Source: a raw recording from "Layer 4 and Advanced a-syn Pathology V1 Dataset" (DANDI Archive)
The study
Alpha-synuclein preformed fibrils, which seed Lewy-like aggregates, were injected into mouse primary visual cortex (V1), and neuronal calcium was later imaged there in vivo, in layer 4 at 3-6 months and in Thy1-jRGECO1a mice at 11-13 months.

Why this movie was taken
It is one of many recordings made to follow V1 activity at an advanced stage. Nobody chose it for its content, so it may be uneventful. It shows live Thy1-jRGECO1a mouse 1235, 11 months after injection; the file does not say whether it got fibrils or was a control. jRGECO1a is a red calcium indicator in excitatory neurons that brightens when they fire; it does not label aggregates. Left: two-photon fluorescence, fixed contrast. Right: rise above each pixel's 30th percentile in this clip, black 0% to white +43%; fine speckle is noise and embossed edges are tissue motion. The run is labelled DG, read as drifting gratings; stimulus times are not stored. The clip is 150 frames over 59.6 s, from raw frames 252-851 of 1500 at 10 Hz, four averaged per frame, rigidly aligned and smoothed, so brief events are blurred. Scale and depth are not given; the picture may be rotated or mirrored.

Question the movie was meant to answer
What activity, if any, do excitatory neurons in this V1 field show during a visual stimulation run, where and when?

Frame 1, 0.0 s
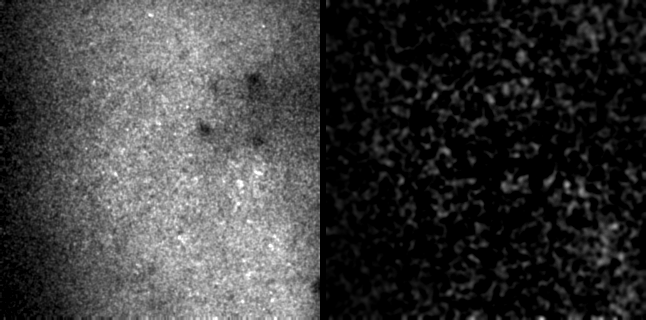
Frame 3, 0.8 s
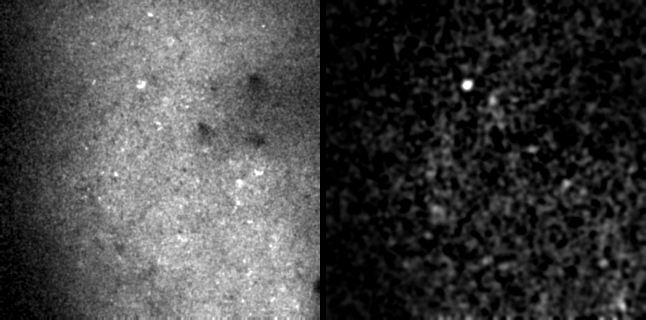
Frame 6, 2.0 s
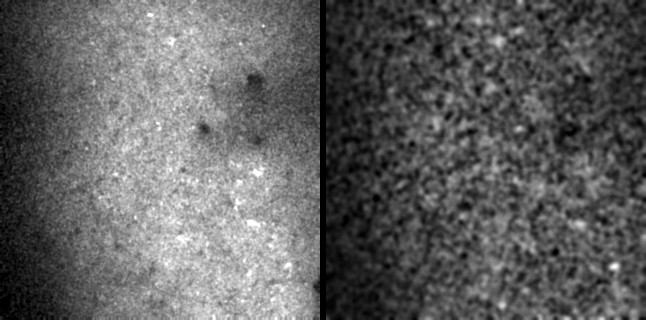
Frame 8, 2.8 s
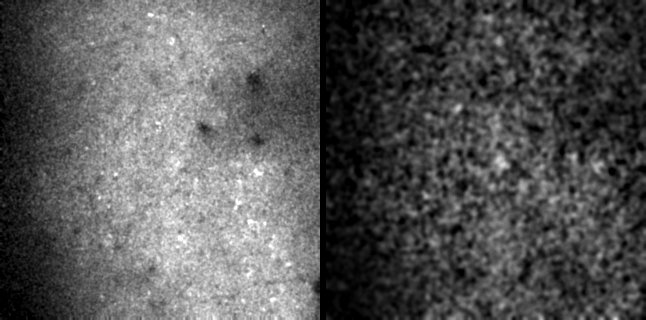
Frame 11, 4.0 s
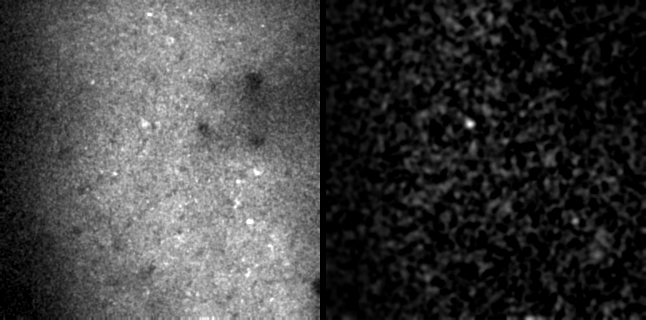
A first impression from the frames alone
Shared neuropil calcium rises recur about every 4 s for the full minute. The kymograph shows upright bands recurring through the clip, and the notes count 15 rises with a mean spacing of about 4.1 s. Each rise lifts most of the field nearly together and ends within about 1 to 3 s. Shared fluctuation of V1 neuropil is known, and gratings on a fixed timetable are the simplest explanation, but stimulus times are absent. The notes report a similar cycle in three of five grating-labelled recordings and not in a spontaneous recording from this mouse. That supports visual drive but leaves open why the other two lack it. Rhythmic arousal, motion or slow network oscillation remain possible.

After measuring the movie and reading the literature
Visual cortex glow pulses every four seconds
During a run labelled as moving stripes, the glow reporting nerve-cell activity across a patch of mouse visual cortex rose and fell about every four seconds, and because three of three mice with a measurable beat share this period, an unrecorded stimulus timetable is the likeliest cause.

The test that would settle the cause, locking to stimulus onset, cannot be run: the record stores no stimulus times. What follows is a firm observation with an inferred cause.

Excitatory tissue in this V1 field pulses about every 4 s for the whole minute: 15 peaks, mean interval 4.06 s, SD 0.39 s, with over half of the spectral power at 0.23-0.27 Hz. Neuropil pulses almost in step across the field (phase spread 0.08 s), including the vessel-shaded patch and dim margin (r = 0.93 and 0.92 with the field). Pulses vary several-fold in height and some are double.

Processing is unlikely to have made it. Temporal averaging and smoothing cannot create a narrow line shared by several movies, and the left panel does not use the moving baseline of the right. The 59.6 s excerpt limits frequency resolution to about 0.017 Hz. Aliased breathing or heartbeat needs the raw frames to exclude. In-plane motion explains 5.5% of the trace, and the increment scales with baseline, unlike stray light. A shared gain change is excluded in 3 of 5 grating-labelled runs, this one included: local patterns still recur at 3.98 s after gain is divided out, and a pure-gain simulation shows nothing. In this mouse's second run that test is not decisive.

The line is significant in 4 of 5 grating-labelled runs, 3 of 4 mice, and not in the 1 spontaneous run. Pooled, 0.25 Hz is the top frequency whichever run is left out. The spontaneous run is another month and field, and a beat of 1% (or 2-3% at an unlucky phase) could have been missed.

Several measurements do not help the stimulus reading. Phase to run start is not shared (p = 0.28). Intervals alone do not prove a clock (p = 0.11). Mouse 1229 has no significant line in its field mean. No repeat of direction patterns was found. Weak shift lines occur in 1232 and 1159.

An endogenous rhythm would need the same period in three mice, so a stimulus cycle near 4 s remains the simplest account. Reliable, field-wide neuropil responses to drifting gratings are published (PMC5519560), and grating responses occur in Thy1-jRGECO1a mice (PMC6181368). The source paper was not found. Treatment is unstated, so nothing bears on synuclein pathology. What remains is an inferred stimulus period.

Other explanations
1. Endogenous rhythm (arousal, anaesthesia, slow network oscillation), ~7%. For: strong coherence, variable height, no shared phase to run start, no proof of a fixed clock. Against: same period in 3 mice; not detected in the spontaneous run. No pupil, wheel or anaesthesia record.
2. Aliased breathing or heartbeat, ~1%. Frames are 10 Hz raw, averaged by four to 2.5 Hz, so a rhythm near 2.25 or 2.75 Hz (or near 10 Hz in the raw) could fold to 0.25 Hz, though averaging strongly attenuates the former (inference). Needs raw frames; the same alias in 3 mice would be a coincidence.
3. Tissue motion or focus, ~2%. Main movie: no 0.25 Hz line in shifts. But weak lines occur in one shift axis in 1232 (SNR 3.4) and 1159 (4.3) and in the focus proxy of the main movie (2.7) and 1159 (3.0). Axial motion is not measurable.
4. Laser or detector gain, ~1%. Proportional scaling fits, but in 3 of 5 runs local 4 s locking survives gain removal and is absent from a pure-gain simulation. In 1235's second run the local score (0.31) barely exceeds the simulation (0.21), so gain is not excluded there.
5. Additive screen light, ~1%. Increment proportional to baseline, near-zero intercept.
6. Pathology effect: untestable, treatment unstated.

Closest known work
PMC5519560 (opened), nearest: drifting gratings evoke strong, reliable neuropil calcium responses in mouse V1 layer 2/3, with coherence over at least 200 um. Same: shared neuropil pulses during gratings. Differs: known stimulus times (500-600 ms, 1.5 s gap), OGB/GCaMP6s, no fibril study. Left as new: only the inferred ~4 s cycle of this unlogged dataset.
PMC6181368 (opened): Thy1-jRGECO1a V1 cells respond to drifting gratings under anaesthesia, with 1 Hz modulation. Same indicator and area; differs: somatic tuning, neuropil subtracted.
PMC8643497 (opened): striatal fibrils raise spontaneous and whisking activity and synchrony in somatosensory cortex; no visual stimulus.
PMC11785254 (opened): no match for gratings, two-photon, visual cortex or jRGECO.

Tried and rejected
- My first argument against laser gain (local patterns recur at 4 s after subtracting the frame mean) was not sufficient, because a gain change can leave a patterned residue. Replaced by gain division and simulation (one simulated movie per recording).
- Repeating direction order: suggested by similarity peaks at 12, 20, 32 s in 1232, but no slot pair exceeded the shuffle null in any of the five runs tested.
- Shared phase to run start: R 0.57, p 0.28.
- Fixed clock from intervals: not shown.
- First reader's 'three of five': 1159 also has the line under a slower component, giving 4 of 5.
- A check failed on a library argument (rerun as 17); a check returned no output (rerun as 32, 33).

